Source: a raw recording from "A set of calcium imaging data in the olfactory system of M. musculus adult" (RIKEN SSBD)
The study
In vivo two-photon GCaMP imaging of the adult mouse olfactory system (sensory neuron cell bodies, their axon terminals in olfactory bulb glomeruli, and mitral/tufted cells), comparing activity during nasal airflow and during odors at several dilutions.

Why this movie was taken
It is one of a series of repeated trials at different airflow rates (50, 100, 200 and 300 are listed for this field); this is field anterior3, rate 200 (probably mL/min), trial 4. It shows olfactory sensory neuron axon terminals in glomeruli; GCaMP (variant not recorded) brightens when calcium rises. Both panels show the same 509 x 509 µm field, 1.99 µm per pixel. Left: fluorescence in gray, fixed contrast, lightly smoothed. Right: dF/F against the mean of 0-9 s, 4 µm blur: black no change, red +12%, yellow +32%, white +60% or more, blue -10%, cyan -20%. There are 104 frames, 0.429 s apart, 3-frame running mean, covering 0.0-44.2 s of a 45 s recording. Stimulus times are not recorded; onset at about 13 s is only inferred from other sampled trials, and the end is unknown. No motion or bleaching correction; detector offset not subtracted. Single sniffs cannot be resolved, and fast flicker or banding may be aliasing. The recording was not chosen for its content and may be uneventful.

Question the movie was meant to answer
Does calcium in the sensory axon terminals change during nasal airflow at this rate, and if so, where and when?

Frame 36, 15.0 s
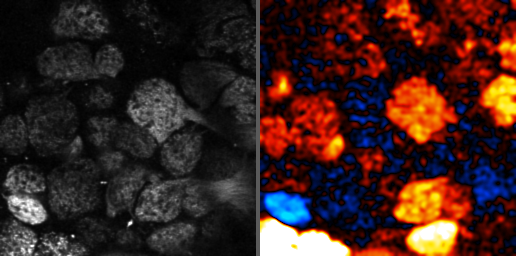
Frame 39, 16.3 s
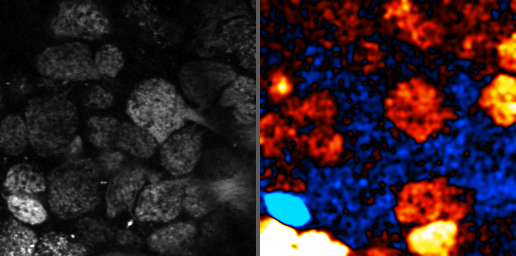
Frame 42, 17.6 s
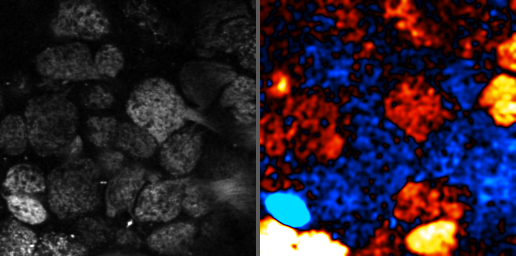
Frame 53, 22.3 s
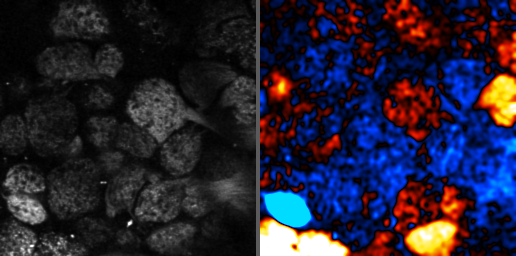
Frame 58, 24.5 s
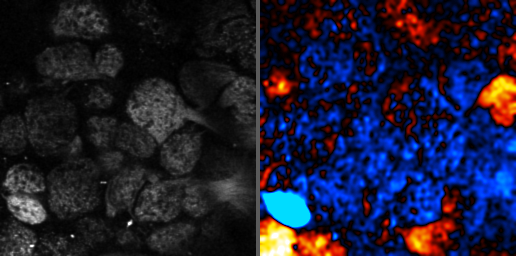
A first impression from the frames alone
One apparent glomerulus separates into two units: the part most active during airflow clears first and the other part keeps a tail of about 20 s. Seen: late in the airflow period the hottest spot lies in the lower part, but after 24.5 s the lower part falls to baseline while the upper part stays near 20% until about 32 s and is still about 10% at the end, with a sharp border between them. The notes report the tail in other trials. A smaller rise combined with a longer tail is not simply the slow end of a bigger response. Inference: two adjoining glomeruli, one with lingering receptor activation, breathing-driven firing, or slow calcium extrusion.

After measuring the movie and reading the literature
Neighbouring smell glomeruli: one outlasts the airflow
In all six recordings of one spot in a mouse brain, two touching clusters of smell-nerve endings switched on together when air flowed through the nose, but when the flow stopped one went quiet within about three seconds while the other stayed active for about 20 seconds.

What cannot be tested comes first: there is no breathing or flow trace, no label and no block of input, so the cause of the tail stays inferred.

What is seen is firm. At the right edge of this field a patch of sensory axon terminals brightens as one when air flows. When the flow ends, about 24 s, it splits, in 6 of 6 movies. The lower part is below a tenth of its flow level at about 26 s in 4 of 4 movies at rates 200-300. The upper part still holds 57-62% of its own. In the main movie it reads 0.42 at 29-33 s and 0.23 at 41-44 s, with the lower at baseline. The late signal falls to half at the same 20-22 µm in 6 of 6. Pixels clustered trial by trial agree with the main movie at 0.82-0.995. Nothing saturates there, movement is under a pixel, and the averaging of three frames cannot make a 20 s tail. I take these as two touching glomeruli. All six movies are one field.

The reader's claim that the more active part clears first fails as a rule: the lower part is stronger in 3 of 6 movies and weaker in 3 of 6.

The shape limits the causes. After a loss of about 40%, the upper signal is flat from 26 to 33 s in 4 of 4 movies at 200-300. A bottom-left glomerulus, in contrast, has a plain falling tail in 6 of 6. At rate 50 the upper signal falls to 0.06 during the flow and is 0.15-0.16 after it, beyond every one of 146 unresponsive patches (largest change 0.038 against 0.097). That return argues against slow calcium removal alone, but it is clean in only 1 of 6. It is absent in 4 of 4 at 200-300, and the rate-100 movie rises while its focus or position changes. A mixture of fast and slow axons therefore remains possible.

The late size grows with the preceding flow, 0.16, 0.39, 0.41-0.47 and 0.62, with one movie each at 50, 100 and 300. This fits input delivered by the air and retained, such as an odour trace. Rebound firing, modulation and resumed breathing are not excluded.

The record has no paper text, and the probable source could not be read. The nearest result opened is long post-odor activity in mouse bulb output dendrites, in a paper that says sensory activity largely ceases after odor (PMC13066794). Left as new is a long tail in sensory terminals after airflow, in one of two touching glomeruli. It is a new case of a known kind. A test: scrubbed air, recorded breathing, and a plugged nostril just after flow ends.

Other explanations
1. Rebound or receptor-intrinsic firing of the sensory axons: about 20%. For: the 50_1 return is dated at about 24.5 s, near offset. Against: one clean movie; at 200-300 no fall-and-return.
2. Presynaptic modulation or brain state: about 12%. For: can be glomerulus-specific. Against: neighbour and control lack it; detrended correlation with the other tailed unit is -0.44 to 0.22.
3. Slow calcium removal or slow indicator in some axons of the upper unit: about 10%. For: a plain monotonic tail occurs in the bottom-left glomerulus in 6 of 6, and a mixture of fast and slow axons would give a fast fall then a slow one. Against: flat 26-33 s in 4 of 4 and the return in 50_1. The movies at 200-300 alone do not rule it out.
4. Breathing alone: about 10%. For: no trace to exclude it. Against: late size rises with flow rate; the level was not there before flow.
5. Motion, focus, bleaching: about 3% for the main movie; a real concern for the late rise in 100_4.
Separate question: one glomerulus with compartments rather than two, about 10%. A milder late/evoked gradient inside the upper unit repeats between trial halves (r = 0.90), so upper is not uniform.

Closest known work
Nearest, PMC13066794 (opened, passages): long-lasting odor OFF responses in mouse bulb glomeruli, in mitral/tufted dendrites; it says sensory neuron activity largely ceases after odor offset. Same: glomerulus-specific post-stimulus activity. Left as new: the signal here is in sensory axon terminals and follows airflow.
PMC13116878 (opened, passages): says airflow evokes sensory axon responses in about 50% of glomeruli, amplitude differing by glomerulus. Differs: no offset time course in the passages read.
PMC6265328 (opened, passages): functional microdomains inside apparent glomeruli, 4.8% of active glomeruli in OMP+/- mice. Differs: defined by odor tuning, not offset time.
PMC6768483 (opened, passages): glomerular responses to flow rate and pressure; no long tail in the passages read.
PMC7335155 and PMC8085013, opened, passages: no post-airflow tail found.

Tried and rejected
Went against my reading:
- Return after offset at 200-300: not found, 0 of 4; corrected change -0.013 to +0.017, inside the null. The humps near 30 s are not claimed.
- Return in 100_4: +0.09 beyond the null maximum 0.035, but texture correlation fell to 0.90, so not counted as clean.
- 50_1 rise: already 0.154 at 25.7-28 s, then 0.161; the return happens between 19-21 s and 26 s, not as a slow climb.
- Residual (upper minus scaled lower) onset: 21.5-24.5 s, partly before offset, and dependent on equal adaptation; a hint only.
- Border width: 4 µm in two trials, erratic in four; dropped.
- Upper unit not uniform.
Passed: registration and control subtraction; random pixel halves for 50_1, 0.067 to 0.152 and 0.061 to 0.160; interior pixels only, 0.054 to 0.174, and raw, minus-control and minus-lower versions.
Not run: 50_2 (five-movie limit), labelling, depth, input block.
Processing: the 3-frame mean and 4 µm blur can soften a border by a few µm and a time by about 0.4 s; they cannot make a 20 s tail. The missing offset correction and the gray decoding change sizes, not which part persists.
Correction to my first draft: I had written that lower exceeds upper 'in four trials'; it is 3 of 6. The upper unit loses about 40% at offset, not a third.

